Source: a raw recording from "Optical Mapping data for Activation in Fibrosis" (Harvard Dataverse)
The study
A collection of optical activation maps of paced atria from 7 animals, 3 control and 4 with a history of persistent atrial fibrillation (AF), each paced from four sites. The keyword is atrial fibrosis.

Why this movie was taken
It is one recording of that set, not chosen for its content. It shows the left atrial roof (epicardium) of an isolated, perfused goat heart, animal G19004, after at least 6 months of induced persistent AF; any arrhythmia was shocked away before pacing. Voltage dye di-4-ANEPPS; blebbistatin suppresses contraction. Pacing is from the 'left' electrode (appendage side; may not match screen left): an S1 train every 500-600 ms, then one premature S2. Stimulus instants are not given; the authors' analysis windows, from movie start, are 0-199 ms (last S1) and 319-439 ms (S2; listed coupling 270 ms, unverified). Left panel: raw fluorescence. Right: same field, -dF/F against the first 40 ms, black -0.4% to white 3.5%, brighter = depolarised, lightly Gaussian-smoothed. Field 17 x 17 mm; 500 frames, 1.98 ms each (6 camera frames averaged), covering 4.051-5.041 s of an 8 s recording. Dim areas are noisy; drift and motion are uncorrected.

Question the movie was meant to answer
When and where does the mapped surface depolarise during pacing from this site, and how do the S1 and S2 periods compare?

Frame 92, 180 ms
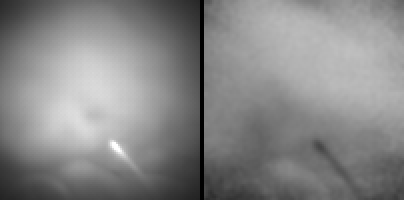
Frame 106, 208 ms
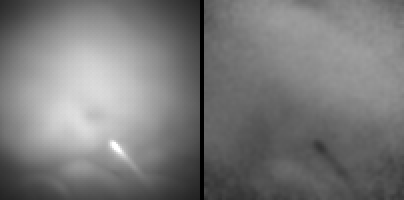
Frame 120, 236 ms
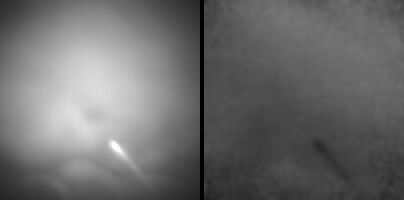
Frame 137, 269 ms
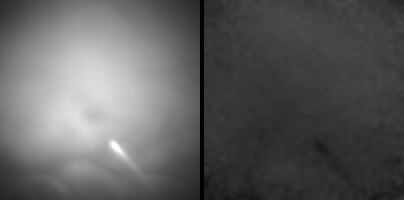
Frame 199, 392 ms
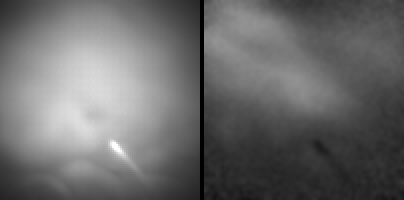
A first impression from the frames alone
The spot below the tract lags it in S1 but fires almost with it in S2. Seen: the same isolated spot fires across dimmer tissue in both beats. In S1 the nearby tract is already depolarised at 97 ms and the spot follows at about 110-118 ms. In S2 the nearby tract is still rising at 392-398 ms when the spot appears at 394 ms. Established: a premature beat usually lengthens delay across a weak junction. Inference: a lag that shortens is hard to explain by slow surface crossing from the tract, and suggests that a separate, probably deeper, path feeds the spot and lost less time in S2. A repeated site also suggests a fixed anatomical breakthrough.

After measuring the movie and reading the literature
An early beat exposes a hidden atrial route
In one goat atrium with a history of fibrillation, a small spot fires 18 ms after the main surface wave on the one regular beat seen, but level with it on the one early beat, apparently before the visible tissue around it, which suggests it was then fed by a route outside the imaged surface.

Two things cannot be tested in this movie: the depth of the route that feeds the spot, and whether the event repeats, since there is one S1 and one S2 beat in one animal. A third was tested and came out against the first reader: on the regular beat the spot is not earlier than its surroundings (8, 9 and 7 of 12 directions at three radii), so a fixed breakthrough in both beats is not shown.

The observation itself holds. By maximum slope the tract leads the spot by 18.0 +/-0.5 ms in S1 and 0.6 +/-0.6 ms in S2. The shortening covers about 31 mm2 of the lower strip, not only the spot.

In S2 the tissue toward the tract fires at about 405-409 ms, after the spot at 393 ms. With scattered tract light removed, the spot precedes 12 of 12 directions at 0.85, 1.5 and 2.2 mm, and this survives 0.75-1.25 of the subtraction. Without subtraction the 0.25% threshold gives only 7-9 of 12, and maximum slope gives ties and two earlier sites. The breakthrough reading therefore rests on a modelled correction, and I put it at about 75% for a non-surface or off-field route.

Prematurity still slows conduction. From 24 of 30 usable points in the left entry patch, the interval is 273 ms, near the listed coupling. Delay from there to the tract grows by about 22 ms, and to the spot by about 5 ms. That the spot's route lies deep is inference.

Could processing have made this? Spatial and temporal smoothing and six-frame averaging blur edges and limit timing to about a frame, so the small margins at 0.85 mm are weak. They cannot turn an 18 ms lag into 0.6 ms, because both beats received the same processing. Scatter adds an early foot and is the main bias; motion predicts about 0.1%. The excerpt starts before the last S1 and hides earlier beats, which is why repeatability is unknown.

In the other five movies, a search that finds the known spot gives no pixels in four; in G19013 it flags small scattered patches that the maximum-slope points checked did not bear out.

The matched paper counts slow area and does not discuss breakthrough. Human two-sided mapping already shows that extrasystoles reduce inter-layer asynchrony in 15% of beats and increase it in 28%. What remains new is one clearly timed goat left atrial example with unequal added delay on two routes.

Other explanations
1. Scattered tract light or reflection from the streak. For: in S2 tract and spot coincide; without scatter subtraction the spot is not earliest all round. Against: own upstroke 18 ms after the tract in S1; S2 signal exceeds scaled scatter by 0.4-0.7%. About 5%.
2. Motion or glare displacement. Against: predicted 0.1% versus about 0.7% excess; action-potential time course. About 3%.
3. A thin surface path from the tract, hidden under blur or the saturated glare. For: neighbouring times at 0.85 mm differ by about a frame. Against: tissue toward the tract fires later in S2, and the path would need to speed up from 18 to about 1 ms over 4.4 mm. About 7%.
4. A route around the field edge over a curved or separate dim structure (counted within the 75% as off-field, about 15%). For: the whole lower strip, about 31 mm2, shows the short interval, not only a spot. Against: bottom and lower-right sites fire later, 410-425 ms, though signal there is weak.
5. Ectopic or wire-induced firing coinciding with S2. For: one S2 only, streak may be a pacing wire. Against: 279 ms interval fits the 273 ms entry interval plus a small delay; onward sequence as in S1. About 5%.
The remainder is unassigned.

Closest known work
Nearest: PMC7074567 (opened, passages): human atrial extrasystoles, both layers recorded; asynchrony between layers increased by 15 ms or more in 17 of 60 beats (28%) and decreased in 9 (15%). Same: a premature beat can reduce as well as increase timing differences. Differs: mainly right atrium, spontaneous beats, no fixed spot followed. Left as new: one paced S1-S2 pair on the goat left atrial roof in which a spot changes from lagging the tract to level with it, with unequal added delay on two routes.
PMC8496790 (opened, source): same data type; slow regions expand in S2 in persistent AF; nothing on breakthrough or a shortened lag.
PMC9390318 (opened, passages): programmed extrasystoles with endo-epicardial mapping; discusses unequal effects on the layers; human right atrium.
PMC7047215 (opened, passages): epicardial breakthrough defined and modelled, plus patient AF; not an S1-S2 pair.
PMC11584087 (abstract only): bilayer model of breakthrough.
Eckstein 2013 was seen only as a citation and not opened.

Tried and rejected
The first island detector missed the known spot, so its negatives are not used; the a check search, which finds it, replaces it. The first version of the ring sensitivity test wrongly counted never-crossing sites as early; a check corrects it. Breakthrough in both beats: rejected as a finding, because the spot is not earliest in S1. Unsubtracted early thresholds and maximum slope do not give a clean ring in S2 and are reported as evidence against. A spot-only description: the short interval covers the lower strip. A site-by-site scan in S2 at the 0.25% level passes 63 of 1470 sites, rows 77-85, and in S1 passes 7, all listed ones near (80,24) and none at the spot.

